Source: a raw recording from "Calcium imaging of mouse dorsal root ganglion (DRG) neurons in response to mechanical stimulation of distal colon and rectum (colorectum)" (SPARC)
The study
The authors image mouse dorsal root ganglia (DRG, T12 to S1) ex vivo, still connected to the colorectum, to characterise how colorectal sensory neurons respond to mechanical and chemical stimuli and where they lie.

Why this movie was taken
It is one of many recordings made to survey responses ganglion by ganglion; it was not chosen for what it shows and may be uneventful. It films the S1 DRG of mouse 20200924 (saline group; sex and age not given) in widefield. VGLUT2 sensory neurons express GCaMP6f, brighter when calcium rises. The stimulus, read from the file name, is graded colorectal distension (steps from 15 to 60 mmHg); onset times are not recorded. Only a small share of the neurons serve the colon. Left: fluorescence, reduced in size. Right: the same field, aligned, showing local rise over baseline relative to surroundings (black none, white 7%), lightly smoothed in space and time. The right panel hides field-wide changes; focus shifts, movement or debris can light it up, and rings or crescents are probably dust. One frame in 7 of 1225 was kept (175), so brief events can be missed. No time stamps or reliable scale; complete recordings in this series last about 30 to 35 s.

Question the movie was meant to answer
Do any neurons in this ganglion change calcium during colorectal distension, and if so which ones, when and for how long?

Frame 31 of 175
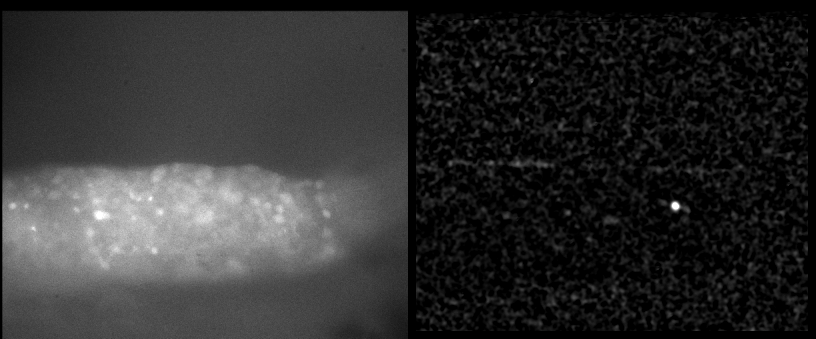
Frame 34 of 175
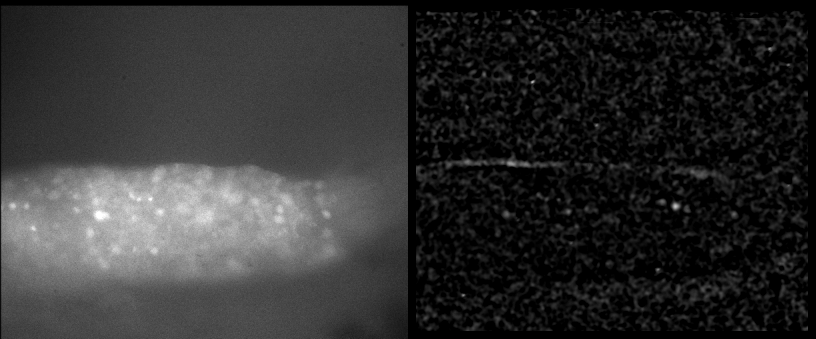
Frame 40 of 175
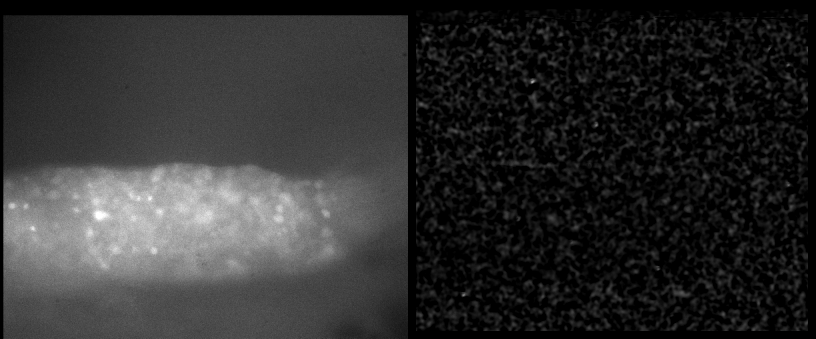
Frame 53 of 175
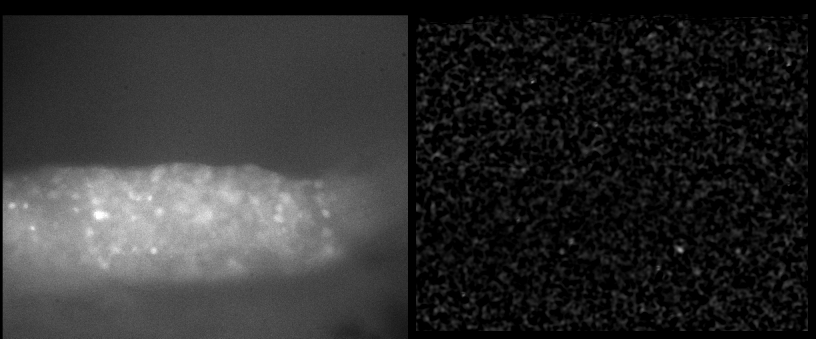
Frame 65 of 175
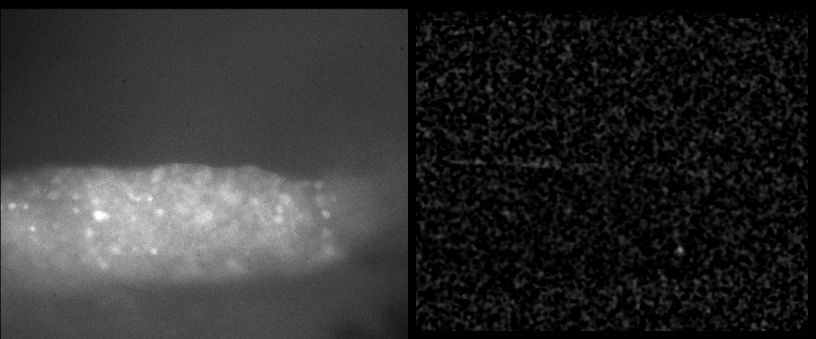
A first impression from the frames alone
Afferent answers the two weakest loads and is silent in the two strongest. Seen: the soma gives two bursts of about 16% in the first pull, one of about 10% in the second, and none in the third or fourth, although the ganglion is displaced further each time. Neighbours do not change with it, and its position is identical in frames 20 and 30. Established: low-threshold colorectal afferents usually keep responding as pressure rises, and high-threshold ones join later, so this order fits neither. Inference: possible causes are strong adaptation or inactivation across repeated stretch, an ending that senses early filling or contraction, failure of spikes to invade the soma under nerve traction, or a non-colonic neuron. My notes record the same pattern in a second recording of this ganglion. This is the clearest calcium signal in the movie.

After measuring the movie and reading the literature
Gut nerve cell falls silent at stronger stretch
One sensory nerve cell fired in bursts during the first two, gentler stretches of the bowel and showed no comparable burst in the two later, stronger ones, in both recordings that contain it, but whether the strength or the order of the stretches silenced it could not be tested.

The tests that would settle the cause, steps in another order, recorded pressure and an unstimulated recording of this ganglion, do not exist in the data. What follows is one clear cell in one mouse, seen in 2 of the 2 recordings that contain it.

A low-threshold colorectal afferent should keep firing as pressure rises; the group that made these films defines its low-threshold class as cells answering all four pressures. This soma does not. The ganglion is pulled four times, each further than the last, which fits the published steps. The soma brightens by about 16% twice in the first pull and about 10% once in the second; in the third and fourth it stays within 2%. The deposited images give the same without my registration, and the same detector finds almost nothing elsewhere in the ganglion. Focus softens in the later pulls, so I inserted the cell's own burst there with matching blur: it was always found at full size, nearly always at half size and rarely at quarter size. Large bursts are absent; complete silence is not shown.

In a second trial the same soma, matched by its neighbours, again bursts in pulls one and two and not in three and four. It had recovered, so bleaching or lasting damage is not the cause. In that trial another soma answers only the fourth pull, so traction does not block signals in general.

I favour adaptation or inactivation over repeated stretch, at about even odds. A second soma here also fades in two of three recordings, and two weak cells of eight do so in an L6 ganglion of another mouse, which would make fading ordinary. Against it: the bursts are delayed and irregular, the second soma does not fade in the third recording, the other six L6 cells and all three in another S1 ganglion are not early-only, and pelvic afferents are reported to adapt slowly. Another soma here answered different pulls in the two trials, so two matching trials are modest evidence. Placement of the bursts by chance is unlikely jointly (0.4%, post hoc), not within one trial. An ending that senses early filling and a non-colonic neuron remain possible.

The source paper's text does not describe the pattern and its classes leave no place for it; its figures could not be seen. The nearest paper opened, PMC6513768, uses the same classes. New is only the observation, not a mechanism or a class.

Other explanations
1. Ending driven by slow filling or local contraction at low volume: about 20%. For: delays after onset and bursts within a steady pull. Against: no tug linked to the bursts in Lyr3, though the position trace is coarse; in Lyr2 a step of about 1 px (8.8 to 10.1) falls at frame 19, near a burst, which does not go against this rival.
2. Non-colonic or spontaneously active neuron: about 15%. For: irregular, not locked to onset. Against: quiet before pull 1 and in the last 45 frames, similar timing in two trials; circular shift puts all events in pulls 1-2 in 5.7% and 7.4% of shifts, 0.4% jointly, but each trial alone is not significant at 5% and the test is post hoc. No unstimulated recording, so the second refuting test was not done.
3. True preference for low pressure, whatever the order: about 7%. Nothing here separates it from adaptation.
4. Spikes fail to reach the soma under traction: about 4%. Against as a general block: in Lyr2 a soma at 142,264 responds only in pull 4 (17.5%). A single axon could still be affected.
5. Focus loss, misalignment or processing: about 4%. Against: insertion test, opposite sign in neighbours, same result in the unregistered panel. Firing at a quarter of the size could be hidden.

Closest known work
Nearest, opened: PMC6513768, same group and preparation, graded distension, 791 cells, 8.3% in S1. Same: cells answering low pressure; few spikes near threshold, which fits sparse bursts. Differs: low-threshold cells are defined by answering all four steps. Left as new: a cell answering only the first two, twice.
PMC7991386 (opened): source method, same classes.
PMC6288476 (opened by word search): muscular afferents answer under 20 mmHg; pelvic ones adapt more slowly to maintained distension than splanchnic ones. Adaptation is thus a known kind, but within one distension, and slow pelvic adaptation speaks mildly against my explanation.
PMC3791392 (opened by word search): rectal endings discharge continuously under maintained stretch; opposite behaviour.
PMC9806170 (opened by word search): most colon DRG cells are low-threshold and wide dynamic range.
PMC4630284 (abstract only): rapidly adapting enteric neurons; another cell type.

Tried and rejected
Lyr1 for the same soma: predicted x about 417, outside the 408 px frame. Focus loss: rejected for large bursts by insertion. General conduction block: rejected. My earlier statement that cells in two other mice persist or grow was wrong for L6 and was replaced by counts after measuring each step: of 8 L6 cells, 2 weak ones are early-only, 1 answers steps 2-3, 5 persist; of 3 S1 cells, 2 answer mainly steps 3-4 and 1 only step 3. Those step windows come from 1-2 px shifts and are approximate. The cell at 272,250 (Lyr3) = 360,263 (Lyr2) answers pull 2 in one trial and pull 4 in the other, so response patterns need not repeat. Many other bright spots in Lyr3 and Lyr1 follow displacement and were treated as focus artefacts. The shear movie is another mouse, zymosan, with flow-driven cells, and no control for spontaneous firing. Literature searches gave no match; only open papers are covered.

